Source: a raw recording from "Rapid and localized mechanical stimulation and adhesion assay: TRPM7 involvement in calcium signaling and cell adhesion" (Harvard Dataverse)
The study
The authors built a device that briefly vibrates the gel beside a cell with a glass probe (about 207 Hz), and used it with an adhesion assay to study calcium signalling in human umbilical vein endothelial cells (HUVECs). One series varies the gel coating; the other compares siRNA against the ion channel TRPM7 with non-targeting siRNA.

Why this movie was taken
It is one of many single-field recordings in the siRNA series, from the TRPM7 siRNA group (siRNA given 2 days earlier, per the file name). Cells express the ECFP/YPet Cameleon calcium sensor on fibronectin-coated, 20 kPa polyacrylamide gel at 37 C. Left: DIC. Right: same field, YPet/ECFP ratio (higher = more calcium), log scale: blue <=1.5, cyan 2.0, green 2.7, yellow 3.7, red >=5. Brightness follows sensor fluorescence; colour in dim areas is unreliable. 40x widefield, about 0.4 µm per pixel (inferred). 26 unevenly spaced frames over 651 s: every 30 s to 120 s, a pause, then 215 s, every 6-10 s to 291 s, then every 30 s. The stimulus falls in the pause between frames 5 and 6; vibration is not filmed and probe position is not logged. Channels are smoothed and background-subtracted, with no bleach or drift correction.

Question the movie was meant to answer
Does the calcium ratio of a TRPM7 siRNA-treated cell differ before and after vibration and, if so, where and for how long?

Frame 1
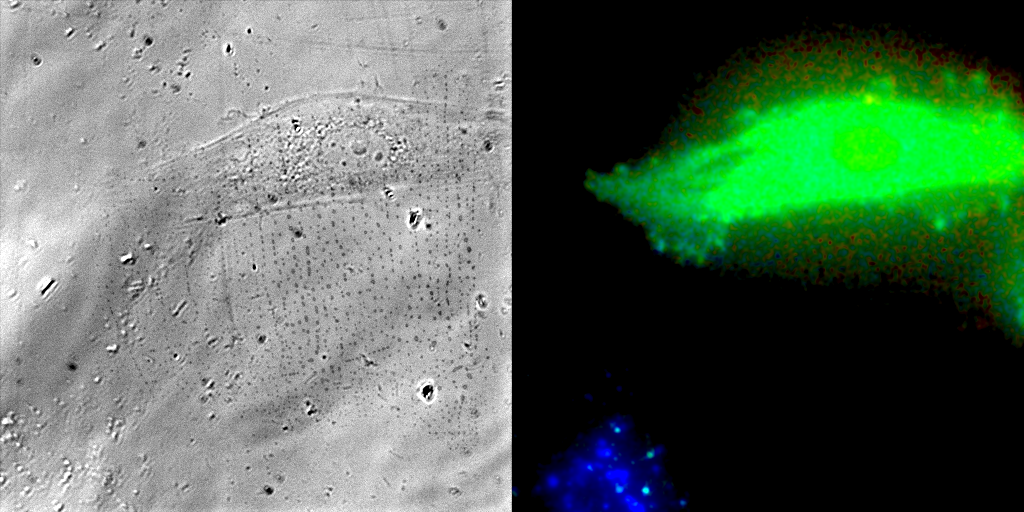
This human umbilical vein endothelial cell keeps cytosolic calcium low by pumping it out across the plasma membrane and into the endoplasmic reticulum, so opening channels in either membrane can raise it quickly. Integrins grip the fibronectin on the gel and link it to contractile actin, giving a vibration of the gel a route to the membrane and its channels. TRPM7, a cation channel fused to a kinase, is one candidate for letting calcium in. siRNA should have lowered it here, though this movie cannot show by how much, and the vibration will test what response remains.

For now the cell is unstimulated, well spread and elongated. Smooth, taut-looking margins run along both flanks, probably backed by actin bundles, and organelles crowd around the nucleus. The Cameleon ratio is nearly even through the cytosol, at about 2.6, with no local hot spot or wave, which fits resting calcium, although one frame cannot establish a stable baseline. The nucleus already reads slightly higher, about 2.8, which may be a property of the sensor there rather than more calcium. The fan-like end reads only slightly lower, about 2.4 to 2.5, and its weaker sensor signal fits a thin sheet of cytoplasm. The dim, speckled patch in the neighbouring area sits at the bottom of the ratio scale and is probably autofluorescence from a cell with little sensor, not a calcium difference.

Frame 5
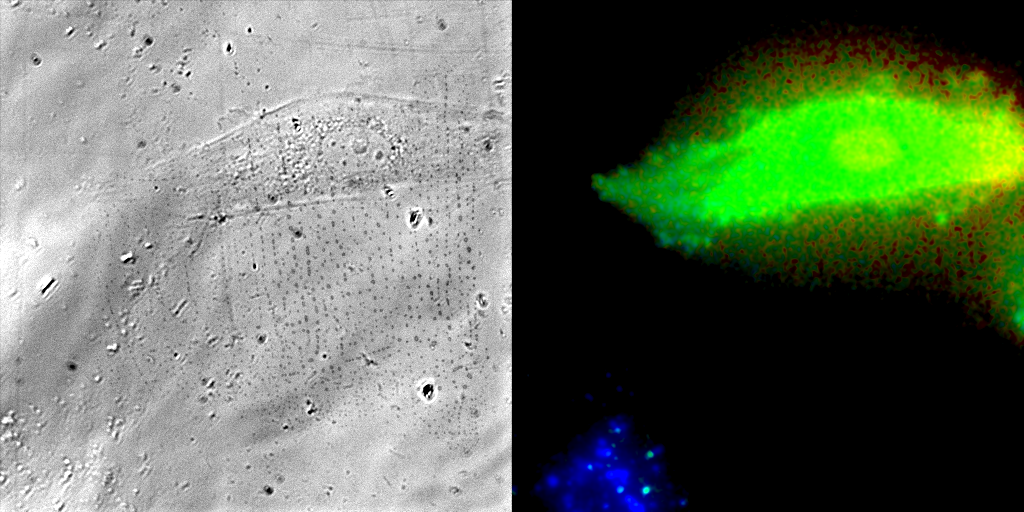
The cell's Cameleon ratio climbs without any vibration, so the single starting frame did not represent a stable resting level. The rise is uneven and soon levels off. By the recording schedule every region has edged up by 30 s; the end opposite the fan then pulls ahead by 60 s and reaches about 3.5 by 90 s, while the cytosol around the nucleus goes only from about 2.6 to 2.9. Between 90 and 120 s nothing climbs further, and the far end eases slightly. The nucleus stays a little above its surrounding cytosol, as it was from the start. This is probably a slow spontaneous calcium increase, with entry or store release outpacing the pumps at that end. Faster bleaching of ECFP than YPet would neither favour one end nor stop after 90 s, so it can explain only a small part. The dim halo, probably blurred light from the cell, simply follows it upward. No travelling wave is resolved.

Meanwhile, the fan's tip withdraws by roughly 3 µm and its lower corner by about 5 µm while the neighbouring speckled patch stays put, probably through adhesion release and actomyosin contraction. Any post-vibration change must be judged against this raised, uneven baseline.

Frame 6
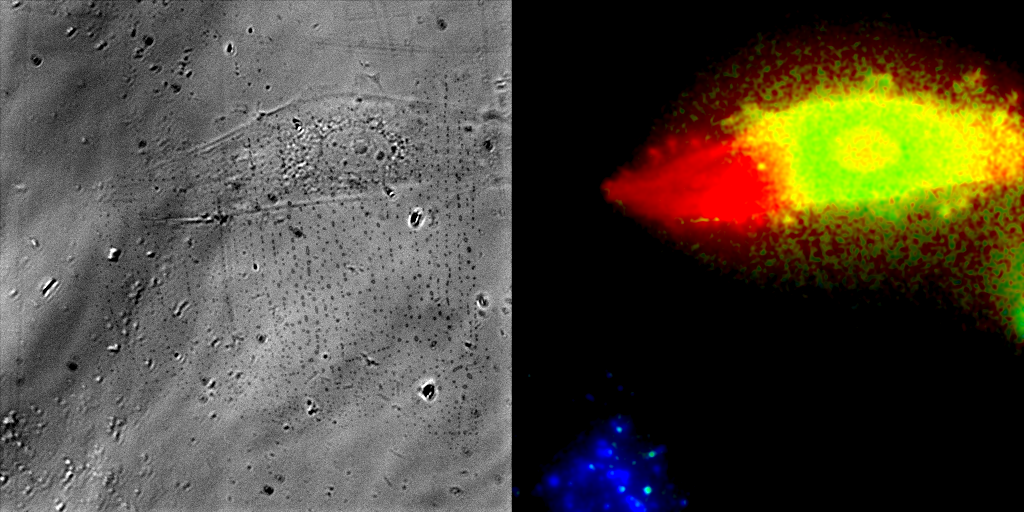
The cell now has a strongly raised calcium ratio concentrated in its thin fan. By the recording schedule this is the first frame after the vibration, about 215 s, with the last baseline frame at 120 s. The fan has jumped from about 2.7 to at least 5, the display's ceiling, while the ratio falls steeply to between 3.3 and 3.7 in and around the nucleus, up from about 2.9 to 3.2; the opposite end has risen from about 3.4 to 3.9. A uniform bleaching shift cannot produce that reversal.

Entry through other stretch-sensitive channels or residual TRPM7 probably loads this thin, high-surface compartment first. In earlier work with a similar device, removing external calcium abolished the response in most HUVECs, whereas emptying the stores mostly left a response near the probe (PMC3203865), so store release alone is a less likely trigger. The gap hides onset and any wave. The probe's position is not logged, but debris on the gel just off the fan has moved about 5 µm and turned during the pause while debris elsewhere stayed put, so the probe may well have touched down on this side.

The fan's tip has drawn in by about 3 µm, but its lower corner has pulled back much further, by roughly 8 to 10 µm, leaving a straight, sharp margin continuous with the taut lower flank. Calcium-driven myosin contraction or adhesions loosened by the vibration could contribute, but withdrawal began before stimulation.

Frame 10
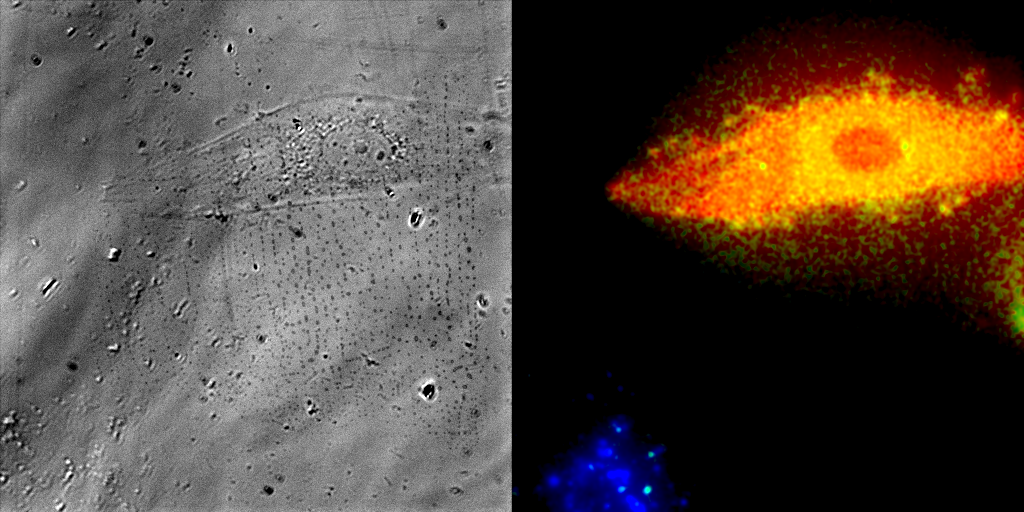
Calcium spreads from the fan into the cell body, and the cell moves from a steep gradient to an almost even, elevated level. By the recording schedule, this takes 36 s. One frame on, only 6 s later, the high-ratio zone has advanced roughly 10 µm toward the nucleus, and the perinuclear cytosol has risen first on its fan-facing side. The far side catches up next, leaving the body near 4, up from about 3.3. The fan then declines from at least 5 to about 4.5.

Diffusion out of the fan would account for the first step, but so thin a compartment probably cannot fill the thicker body alone. Store release there is likely: in other HUVECs vibrated in this way, emptying the stores or blocking phospholipase C mostly kept the response local (PMC3203865). Pumps probably help clear the fan. Organelle buffering could therefore only have delayed the body's rise.

The nucleus rises with the cytosol, probably through its pores. Its slightly higher ratio predates stimulation, so it may be partly optical. The fan's tip keeps withdrawing while its calcium is high, by about 2 µm. That is about 3.5 µm/min, roughly twice the pace before stimulation, which fits extra calcium-driven myosin tension or weakened adhesions, though the interval is short.

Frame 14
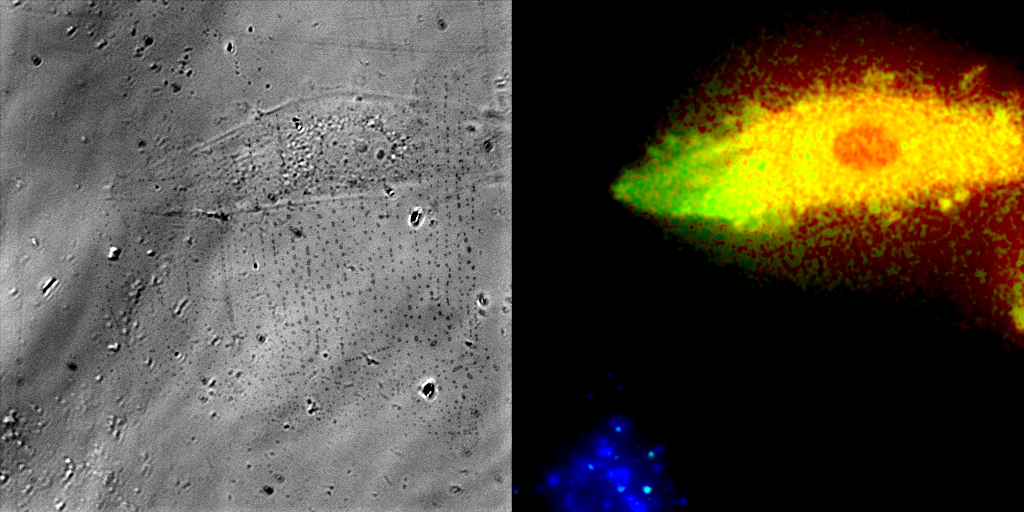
The cell now clears calcium from its fan faster than from its body, reversing the post-stimulus gradient. In 40 s by the recording schedule, the fan falls from about 4.5 to between 3.1 and 3.6, lowest toward the tip, and the low-ratio zone extends toward the nucleus. The perinuclear cytosol peaks near 4.0 and eases only to about 3.9; the far end rises briefly, then drops to about 3.9.

The fan therefore leads both the rise and the fall. Its large membrane area relative to volume would let plasma-membrane pumps empty it quickly, once entry or release there has slackened. The thicker body has more calcium to remove and may still be receiving some. The fan remains above its pre-stimulus ratio of about 2.7, so recovery is incomplete. Frames come every 10 s here, so bleaching per minute should be at its greatest, yet the ratio falls; bleaching is therefore not what sets the level.

The nucleus stays near 4.3, perhaps because calcium must leave through its pores to reach pumps, though its earlier offset weakens that reading. The cell body keeps its shape while the fan's tip withdraws another 2 µm or so, so falling calcium brings neither re-spreading nor a halt.

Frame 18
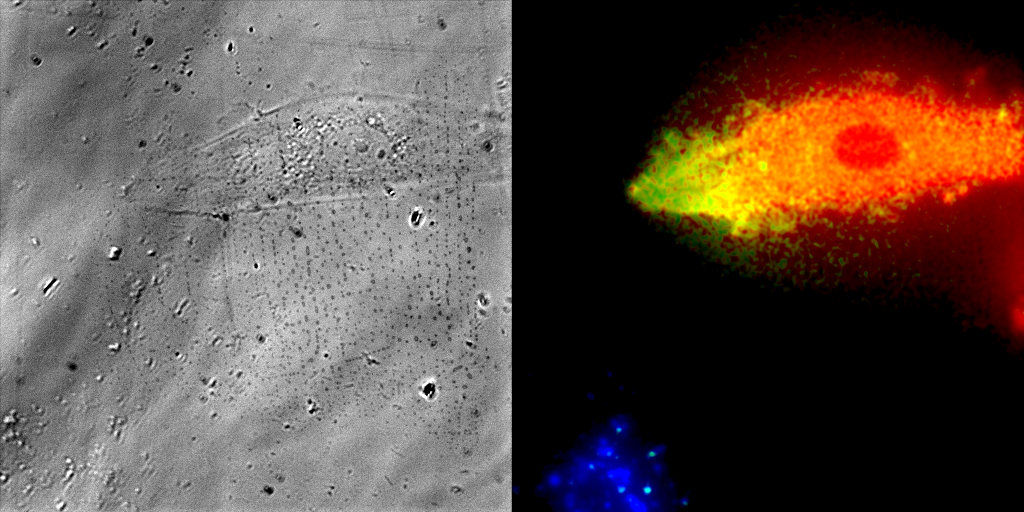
The cell does not settle back to baseline: after a brief further decline, calcium rises again, this time from the end opposite the fan. By the recording schedule the interval lasts 120 s. The fan reaches its low, about 3.0, in the first 30 to 60 s; in that time the far end turns upward, the perinuclear body follows to about 4.4, and the fan rises last, to about 3.5. The nucleus climbs to about 4.9. A strip of sensor signal at the field's edge beside the far end, perhaps a neighbouring cell or another part of this one, reads at least 5 in the interval's first 30 s, while the cell itself is near its low; its weak signal makes the exact ratio uncertain.

The opposite direction suggests a separate second rise, perhaps store release followed by entry, rather than calcium still spreading from the fan; spontaneous activity favoured this end before stimulation too. Bleaching alone would not produce a fall and then a spatially ordered rise, least of all when frames are sparser than before.

The fan's tip withdraws steadily by roughly 6 µm, at about 3 µm/min both while its calcium falls and while it rises. The pace therefore does not follow the fan's calcium from moment to moment. Sustained actomyosin tension and weakening adhesions, perhaps increased by the earlier calcium peak, probably suffice.

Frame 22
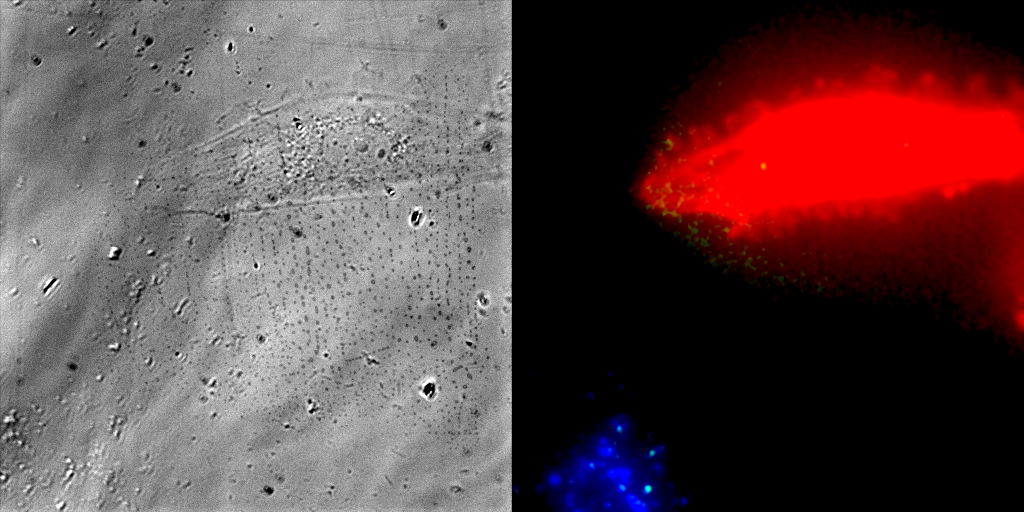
The cell carries its second rise into a sustained, cell-wide elevation: nothing turns down over 120 s by the recording schedule. The ratio passes 5 in the nucleus, then the body, and last the fan, which climbs from about 3.5 to 5 or more. Part of this order only reflects the body's higher start, and above 5 the display hides any remaining gradient or plateau.

Most of the rise is probably calcium, with entry or store release outpacing the pumps everywhere, perhaps through store-operated channels or light-induced stress. Progressive ECFP loss would lift every region by a similar fraction per exposure, as little as the almost flat last baseline step did. Here the fan gains about 10 to 12% per frame while the body gains about 6 to 7%, and the same spacing gave almost no rise late in the baseline. Some bleaching could still add to the climb. The halo is probably blurred light from the cell, so it is a poor test of bleaching.

The fan's tip withdraws another 2 to 3 µm, supported by its shortening lower edge in DIC. Its pace has dropped to little over 1 µm/min although calcium is now higher, so high calcium is not enough to keep it withdrawing fast. The cell keeps its sensor, margins and granular organelles, so it has not ruptured.

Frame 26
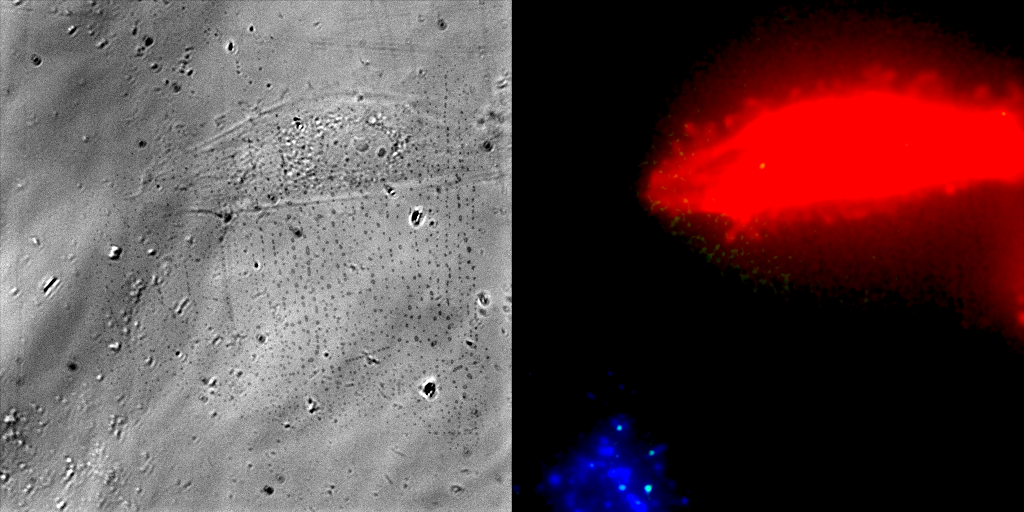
The cell ends the recording without visible recovery. The last low-ratio flecks in its fan mostly disappear in the first 30 to 60 s of this 120 s stretch, leaving nearly the whole cell at or above 5, where the display would hide a plateau or partial decline. The speckled neighbouring patch keeps a steady brightness, arguing against illumination drift, but its ratio sits at the bottom of the scale and its signal is probably autofluorescence, so it cannot test ECFP bleaching. Persistent calcium entry is therefore likely but unproven.

The fan's tip withdraws another 2 to 3 µm while the cell body stays spread, as expected if adhesions there yield to tension. Margins and organelles remain intact.

Overall, calcium differed after vibration: the fan rose first, then the body, and the fan fell to its low within roughly 100 to 140 s of the first post-stimulus frame, without regaining its pre-stimulus level. The later climb cannot be securely tied to vibration. The response suggests some calcium signalling survives TRPM7 siRNA, but residual TRPM7 and the lack of a control within this movie leave the channel's role unresolved.

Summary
This endothelial cell sets its cytosolic calcium by balancing entry and store release against pumps; adhesions and contractile actin could carry vibration to its channels. Times here follow the recording schedule, with frame labels in brackets. Before stimulation (0 to 120 s; labels 0 to 104 s), the Cameleon ratio crept up from about 2.6 to 2.9 in the cytosol, most at the end opposite the fan (about 3.5), and levelled off by 90 s. At 215 s (130 s), the fan had jumped from about 2.7 to at least 5, with the body at 3.3 to 3.7. Over the next 36 s the high zone spread past the nucleus, leaving the body near 4. By 291 s (339 s), the fan had fallen to 3.1 to 3.6, probably because its pumps empty a thin compartment quickly, and it bottomed near 3.0 at 321 to 351 s. A second rise then began at the opposite end, and nearly the whole cell read 5 or more from about 531 s to the end at 651 s. The fan's tip withdrew roughly 20 µm, starting before stimulation, and its lower corner collapsed to a straight edge across the pause.

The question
Partly. The ratio differed after vibration, most clearly in the fan, which was high in the first post-stimulus frame (label 130 s), near 3.3 by label 339 s and lowest soon after. That response ebbed to its low within 106 to 136 s of the first post-stimulus frame, but its onset is hidden in the pause and the low stayed above the pre-stimulus 2.7. The body rose later, to about 4, and never returned to baseline. The late climb (labels 391 to 651 s) is probably mostly calcium, since it differs between regions and the ratio fell when frames were densest, but it cannot be tied to vibration. One non-targeting cell from the series also had a brief first rise and a larger second one, yet recovered within about 2 to 3 min of the second rise's start; a second non-targeting cell and another TRPM7 siRNA cell from the same day hardly responded. With responses this variable, knockdown unmeasured and no unvibrated control, one cell cannot define TRPM7's role or prove vibration was the cause.

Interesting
First, the fan led both the rise and the fall. It may be a separate calcium compartment with dense channels and pumps, or simply the part nearest the probe: gel debris just off the fan shifted during the pause while debris elsewhere did not, and in earlier HUVEC work strain was largest near the probe (PMC3203865). I am confident of the order, not the cause. Moving a logged probe around the cell, with calcium-free medium or store depletion, would separate these.

Second, the late rise began at the end opposite the fan, where calcium had also risen before stimulation, and a strip of sensor signal at the field's edge beside it was already high. That end may be prone to store-operated entry, light stress or input from a neighbour. I am moderately sure of the order and that the climb is mostly calcium, less sure of its size. Unvibrated cells at equal exposure, a wider field, separate ECFP and YPet traces and an end-point calibration would test this.

Third, the fan's tip withdrew at about 1.5 µm/min before stimulation, about 3 µm/min for some 200 s after it, and little over 1 µm/min later, when calcium was highest. Vibration or the first calcium peak may have sped it up, but its pace does not simply follow calcium. I am fairly sure of the change in pace, not its cause. Imaging paxillin with a membrane marker, with or without myosin inhibition, would test tension and adhesion loss.

